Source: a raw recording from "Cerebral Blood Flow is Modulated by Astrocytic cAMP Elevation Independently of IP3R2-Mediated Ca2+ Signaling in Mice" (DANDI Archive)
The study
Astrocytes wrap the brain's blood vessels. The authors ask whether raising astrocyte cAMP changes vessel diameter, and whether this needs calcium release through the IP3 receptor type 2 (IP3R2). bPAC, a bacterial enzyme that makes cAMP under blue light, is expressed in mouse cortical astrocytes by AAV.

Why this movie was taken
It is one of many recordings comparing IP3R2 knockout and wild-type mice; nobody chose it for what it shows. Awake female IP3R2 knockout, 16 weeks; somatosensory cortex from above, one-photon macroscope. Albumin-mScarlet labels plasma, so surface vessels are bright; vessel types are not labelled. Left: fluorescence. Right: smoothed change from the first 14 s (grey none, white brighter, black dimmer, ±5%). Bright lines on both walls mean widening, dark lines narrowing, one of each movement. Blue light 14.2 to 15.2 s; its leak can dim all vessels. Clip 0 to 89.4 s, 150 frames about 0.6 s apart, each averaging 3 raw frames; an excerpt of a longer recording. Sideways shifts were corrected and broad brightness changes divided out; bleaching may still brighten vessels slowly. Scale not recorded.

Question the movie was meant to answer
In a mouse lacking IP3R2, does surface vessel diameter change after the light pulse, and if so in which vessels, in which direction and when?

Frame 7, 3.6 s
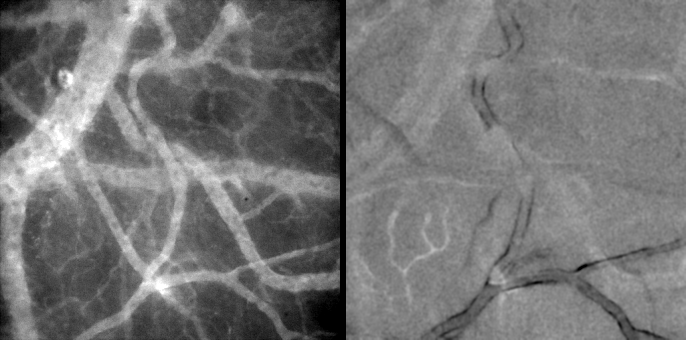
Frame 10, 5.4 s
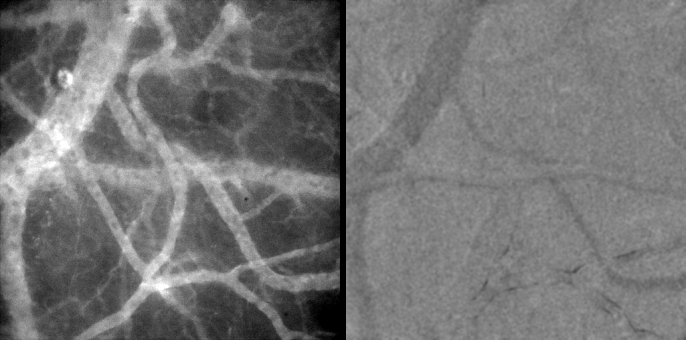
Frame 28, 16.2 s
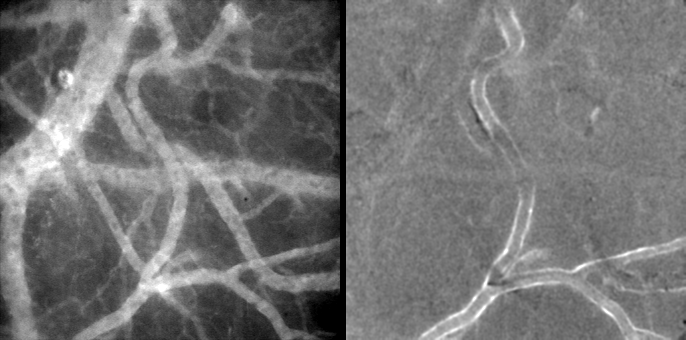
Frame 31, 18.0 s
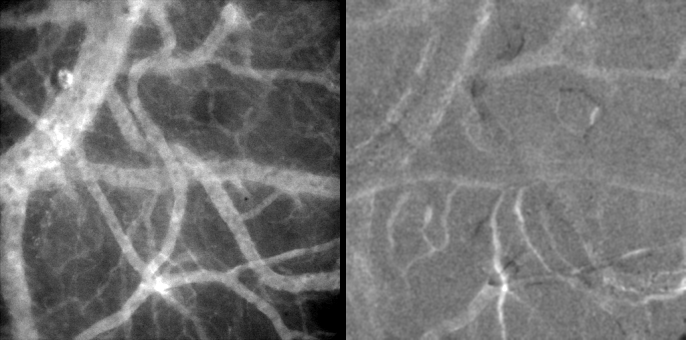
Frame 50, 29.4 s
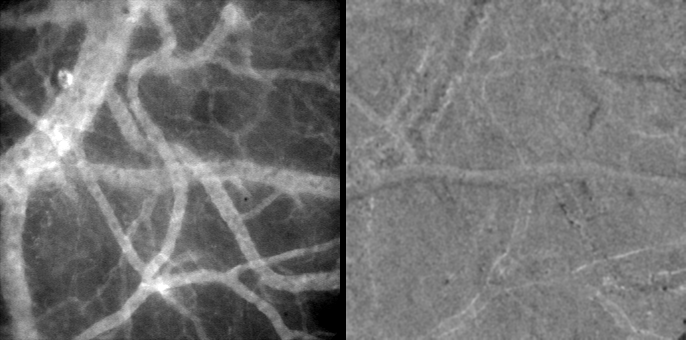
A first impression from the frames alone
Largest arterial dilation peaks about 2 s after the light and is followed by a long constriction, without IP3R2. Frames: paired bright lines run along both walls at 16.2 s (about 17% wide by the notes, against 11% before light). Dark pairs follow at 20.4 s, and ordinary swings return afterwards. The upswing began before or around the pulse, so part of it is spontaneous. Inference: the light, directly or through arousal or cAMP, may have amplified a cycle already under way. If so, response size could depend on vasomotor phase at the pulse, which averaging over trials would hide.

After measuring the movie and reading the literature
Arteries widen after blue light; cause untested
In an awake mouse lacking IP3R2, the brain surface arteries made their widest swing of a 90-second clip about two seconds after a blue flash, adding to a widening that had already begun, and a related study saw similar widening after blue light in mice with no light-sensitive protein.

Tests that could not be run come first: no clip lacks bPAC or light, none records behaviour, and each has one pulse. The cause of the response, and its dependence on vasomotor phase, are therefore untested. The wild-type comparison came out against a general effect: 0 of 2 clips respond clearly.

The dilation itself is real. In this clip five of five arterial segments widen together to +16.7% at 16.2 s, the largest of 18 peaks, then narrow to -11.8% at 20.4 s; fixed thresholds give +18.8% and -15.1%. Moving the assumed onset away from the light gives at most 15.2 points against 20.5. The constriction is less special: about 3 s below -6%, one frame longer than the next longest, and barely deeper than four ordinary troughs.

The upswing began before the pulse: width rose from -7.1% to -1.1% in the last frame before light. From 21 matched unstimulated onsets (12 separate groups), arteries added at most 10.8 points; here they added 17.8. Leak, residual motion and frame averaging do not explain this, but the excerpt covers 450 of 1600 raw frames, so larger swings may lie outside it.

All four knockout clips, from three mice, dilate after the light, and the combined timing test is strong (p of 0.0001 or less under four windows). The two other knockout mice alone give p = 0.0003-0.005. Individually, evidence is uneven: the same mouse's second field was already rising, one knockout has a higher unstimulated peak, and another's response is only its fourth largest. Wild types combined give p = 0.16-0.53. I therefore claim a light-associated dilation for these knockout clips only, and no genotype difference.

What drives it is inference. The nearest paper I opened reports 17.9% dilation to a blue LED in awake mice without any opsin, in a closely related preparation, and suggests that the mouse sees the light and startles (PMC10487464). Light can also relax arterioles directly (PMC5290324). Fast onset and no later diameter shift fit these better than slow cAMP signalling. The weak wild-type response counts against startle as well as against cAMP, since those mice also carry bPAC.

Phase dependence is known too: in anaesthetised rodents it is a sum of evoked and ongoing signals, not amplification (PMC3488699). A flash response added to a rising cycle, followed by the next trough, is sufficient here.

I could not read the source paper; only its title covers vascular effects without IP3R2. What remains new is one example, and a caution that early dilation needs opsin-free, eye-shielded controls.

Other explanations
1. Coincidence with a large spontaneous cycle. For: rise begins one frame before light; an unstimulated +12.2% occurs at 85.2 s; rec_16130432 also rose before light; WT combined test is null. Against: matched onsets and KO timing test. About 20% for this clip.
2. Astrocyte cAMP through bPAC, independent of IP3R2. For: the source title; 4 of 4 KO clips dilate. Against: onset within about 1 s from flat in 2 clips; no sustained change at 20-89 s; published opsin-free response of similar size; WT mice also carrying bPAC show no clear dilation. About 20% as main cause; a smaller share cannot be excluded.
3. Direct photodilation. For: blue light dilates surface arterioles, not veins, in naive mice. Against: authors of the related study argue their spread LED is weaker per volume. Inseparable here from startle and included in the 60%.
4. Multiplicative, phase-dependent amplification (first reader). For: largest percentage peaks are in the mouse with strong vasomotion. Against: addition suffices, and dilation occurs from flat in two clips. Untestable with one pulse per clip. About 5%.
5. Leak, motion or focus. Against: leak dims and ends before the peak; shift 0.13 px or less in this clip. Speaking for some movement elsewhere: shift reached 0.25 px in rec_16130432 and 0.18 px in rec_16130428 near the pulse, and width correlates with shift (r up to 0.41) or sharpness (r up to 0.52) in other clips. In the main clip both correlations are near zero. Below 5%.

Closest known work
NEAREST: PMC10487464 (opened, passages). SAME: awake mice, thinned skull, albumin-mScarlet, blue LED, transient arterial dilation, 17.9% in opsin-free controls and 14.5% with Opto-alpha1AR. DIFFERS: no bPAC, 3 s light, not IP3R2 KO; passages read do not describe an undershoot. Left as new: only a single-clip example in a bPAC-expressing IP3R2 KO.
PMC5290324 (opened, passages): blue light dilates arterioles, not veins, in mice with no light-sensitive protein. DIFFERS: fibre trains, higher intensity.
PMC3488699 (opened, passages): evoked haemodynamics differ with the phase and size of ongoing fluctuations; the phase effect is a linear sum and disappears on subtracting null trials. DIFFERS: anaesthetised rodents, whisker stimulation, haemoglobin.
PMC11023696 (opened, passages): visual stimuli entrain vasomotion in awake mice. DIFFERS: repeated 0.25 Hz stimulus.
PMC3681769 (abstract only): IP3R2 KO mice keep stimulus-evoked flow responses. DIFFERS: electrical and whisker stimulation.
PMC7481125 (abstract only): stimulus-evoked pial artery dilation in awake mice.

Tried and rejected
Apparent vein narrowing of about 5% during light with fixed thresholds shrank to 2.8% or less in three veins and 3.0% in the horizontal vessel with per-frame thresholds, so it is mostly leak. The vein chosen in rec_16130432 failed to measure (base 0.8 px). Nearest-neighbour forecasts gave residuals at light of 15.0 and 15.9 points in the main mouse, exceeding all others, but 1.5 and -2.7 in WT, and they are pulled toward the mean. Peak height against next trough: r = -0.49 (n = 16) in the main clip, -0.41 and -0.01 in two others, so no general rebound. A first six-movie test (p = 0.00015) excluded onsets near the light; including them under four windows gives p of 0.0007 or less, but WT alone stays null, so the six-movie claim was narrowed to KO. A KO-WT difference was rejected as untestable with two WT clips. No slow diameter shift was found.

